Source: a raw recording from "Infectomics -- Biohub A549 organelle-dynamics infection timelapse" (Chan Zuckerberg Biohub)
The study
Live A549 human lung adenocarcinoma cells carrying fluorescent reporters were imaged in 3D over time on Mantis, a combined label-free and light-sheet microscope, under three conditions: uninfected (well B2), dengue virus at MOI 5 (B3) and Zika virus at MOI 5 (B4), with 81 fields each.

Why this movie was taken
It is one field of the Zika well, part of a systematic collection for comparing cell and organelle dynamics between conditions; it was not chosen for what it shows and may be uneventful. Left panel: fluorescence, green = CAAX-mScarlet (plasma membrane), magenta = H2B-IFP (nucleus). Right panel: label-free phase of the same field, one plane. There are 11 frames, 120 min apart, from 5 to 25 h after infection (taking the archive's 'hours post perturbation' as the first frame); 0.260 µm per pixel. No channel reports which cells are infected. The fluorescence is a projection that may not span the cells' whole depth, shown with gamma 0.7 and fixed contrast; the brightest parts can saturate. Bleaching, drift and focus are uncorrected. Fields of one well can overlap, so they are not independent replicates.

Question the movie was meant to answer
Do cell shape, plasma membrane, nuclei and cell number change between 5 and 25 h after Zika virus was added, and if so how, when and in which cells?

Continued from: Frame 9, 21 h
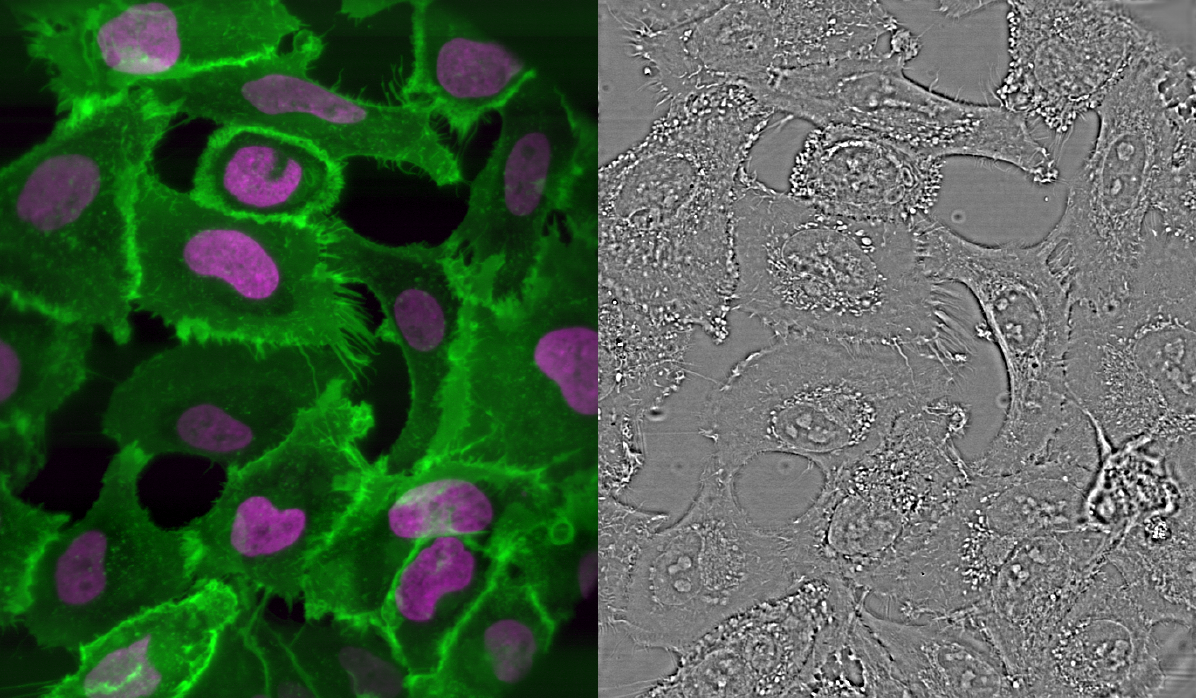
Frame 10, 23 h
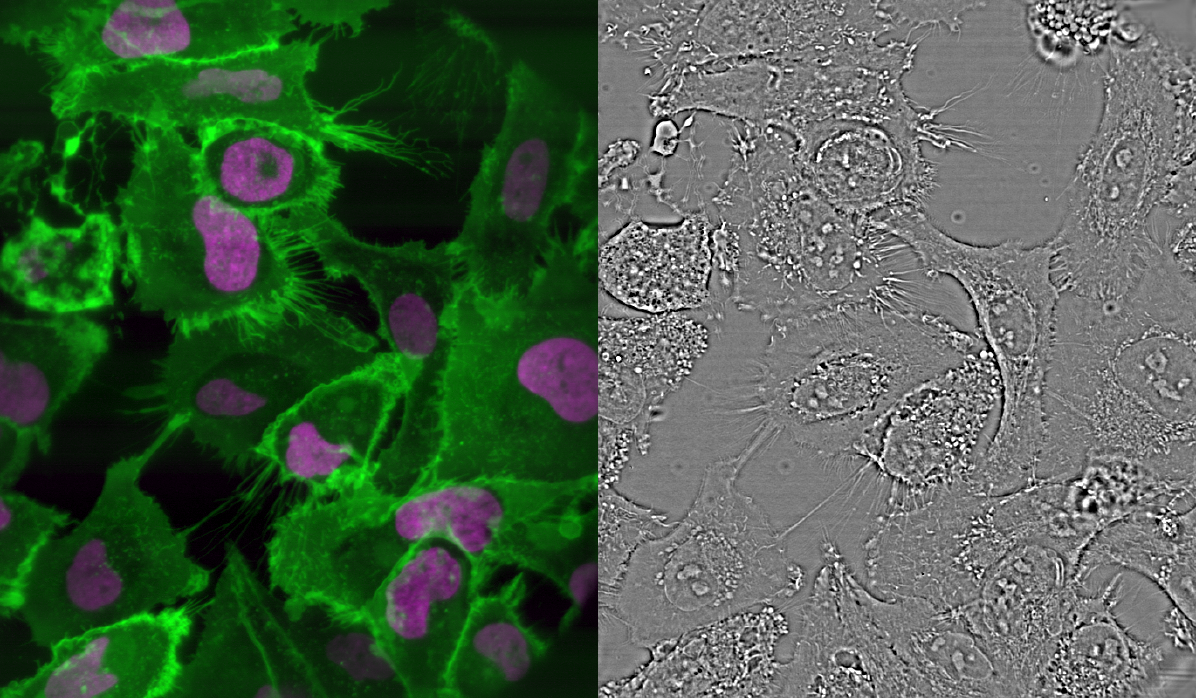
Two more cells appear to have collapsed, so the sheet is losing cells faster than its neighbours can reseal it. The large left-edge cell, flat with an intact nucleus at 21 h, has probably contracted into a thick granular body with a CAAX-rich rim. Only faint, patchy H2B remains inside it, and torn membrane strands and detached fragments lie where it had spread. At upper right, a cell already drawn in and thickened since 19 h has been replaced by a blebbed, refractile mass over a fan of retraction fibres, its nucleus gone. Both changes fit cell death, but the second mass may have lifted out of the projected depth, so mitotic rounding is not excluded there. Zika damage is plausible but would be early: in other A549 work at lower dose, apoptosis was undetectable at 24 h and appeared by 48 h [PMC6912272].

Survivors have also contracted. The ruffled-tip cell has pulled toward the small right-hand cell, trailing long retraction fibres, and the elongated upper cell has withdrawn its arm, widening the gaps. The central and ruffled-tip cells' nuclei have become strongly concave, their hollows facing a neighbour's rounded edge and a granule-rich zone respectively. The compact cell's notch has closed into a ring around an H2B-poor, granular area, arguing against fragmentation.

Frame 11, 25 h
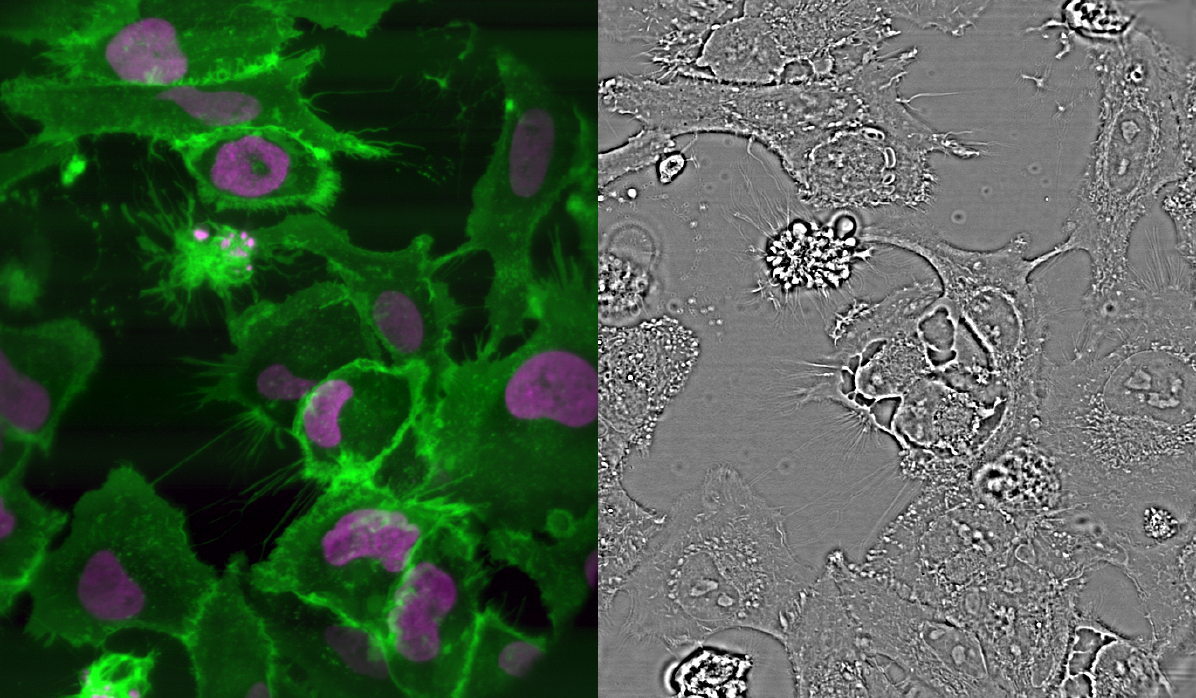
Cell death is now outpacing repair. The broad cell just below the compact cell was spread, with an intact bean-shaped nucleus, at 23 h. It has contracted into a blebbed, refractile mass with radiating CAAX-positive fibres, its H2B split into several small bright pieces. Such condensed fragments are the strongest evidence of apoptosis so far. A cell at the lower-left edge has also collapsed into a dense, CAAX-rich mass, probably dying, although it is cut by the field edge. The left-edge body has lost visible H2B and is a blurred, blistered remnant, confirming loss; less of the upper-right mass is in view, and no daughters are visible.

The vacated area remains open, and the compact cell's nucleus remains uncondensed. The ruffled-tip cell's nucleus has bent into a crescent around a round granular zone, and the central cell's nucleus now cups a similar one. That position fits the one-sided replication clusters seen in most Zika-infected A549 cells by 24 h [PMC13288479], though nothing here marks virus. Smooth, sharp-edged spaces have appeared in phase in the ruffled-tip cell and the weakly labelled cell beside it. CAAX still covers them, unlike true gaps, so vacuoles seem likelier; Zika causes ER-derived vacuolation in other cells [PMC6971992]. Overlying membrane could hide gaps, and this field alone cannot exclude phototoxicity.

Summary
A549 cells hold a loose sheet together by spreading, crawling and rebuilding adhesions. For most of this movie they did so normally. A lower-left cell divided between 5 and 7 h, inferred from its two daughters, which had respread by 9 h. Through 17 h, CAAX-labelled edges ruffled, tore into retraction fibres and closed gaps, while chromatin stayed uncondensed. The central cell pulled away from the cell above until their tether broke by 21 h.

At 19 h a flat cell became a refractile, blebbed mass, probably dead. Neighbours largely resealed around it by 21 h. Two further collapses at 23 h and two at 25 h, one cut by the field edge, outpaced repair and left wide gaps. The clearest death, with fragmented chromatin, is the central cell's former tether partner. Several survivors' nuclei bent, two of them around one-sided granular zones, and probable vacuoles appeared at 25 h. Zika's cytoplasmic replication would fit these changes, but infection itself is not visible, and death by 19–25 h is early compared with A549 apoptosis in other work at lower dose (undetectable at 24 h, present by 48 h) [PMC6912272].

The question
Partly. Shape and membrane changed throughout; up to 17 h this looked like ordinary crawling, whereas from 19 to 25 h up to five cells collapsed, survivors contracted and uncovered area rose from about 19% to 33%. Three uninfected fields showed no comparable collapse from 19 to 25 h and stayed at 14–22% uncovered. Two other Zika fields also contained refractile masses and vacuole-like spaces, but did not open as widely. At 23–25 h, 27–58% of whole nuclei were clearly indented in the three Zika fields against 14–29% in the uninfected ones, a modest difference from few cells. Visible nuclei rose from about 17 to 20 by 21 h and fell back to 17, although cells also crossed the edges. The 5, 7, 19, 23 and 25 h frames carry the evidence. The uninfected fields make routine light damage or sporadic death less likely causes, without excluding them; attributing death to Zika needs more independent fields and an infection marker.

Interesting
1. The compact upper cell contracted by 15 h, then its nucleus became notched (19–21 h) and ring-like around an H2B-poor centre (23–25 h), without dividing. That centre is granular in phase and contains some CAAX signal, so intruding or overlying cytoplasm seems likelier than a nucleolus. The lower-left cell kept a granular zone at its nuclear concavity from 15 h, crawled beside the small cell and ended with a crescent nucleus. Zika replication vesicles cluster on one side of the nucleus in A549 cells [PMC13288479]; moderate confidence that a compartment indents these nuclei, low that it is viral. Stain NS3, dsRNA and lamin.

2. The small right-hand cell's juxtanuclear CAAX patch formed a crescent, split, shrank, returned and vanished between 5 and 21 h. A dynamic endomembrane compartment is likely, viral involvement unknown. Test with faster imaging plus Golgi, recycling-endosome and ER markers.

3. Sharp-edged spaces appear in phase at 25 h in two adjoining cells, the crescent-nucleus cell and one of the early daughters. CAAX still covers them, and another Zika field shows a similar ring enclosing a nucleus within one cell, so vacuoles seem likelier than separating contacts (moderate confidence). One uninfected field had superficially similar slits between crowded cells, so shape alone cannot decide. Dextran outside the cells and an ER marker would distinguish them.

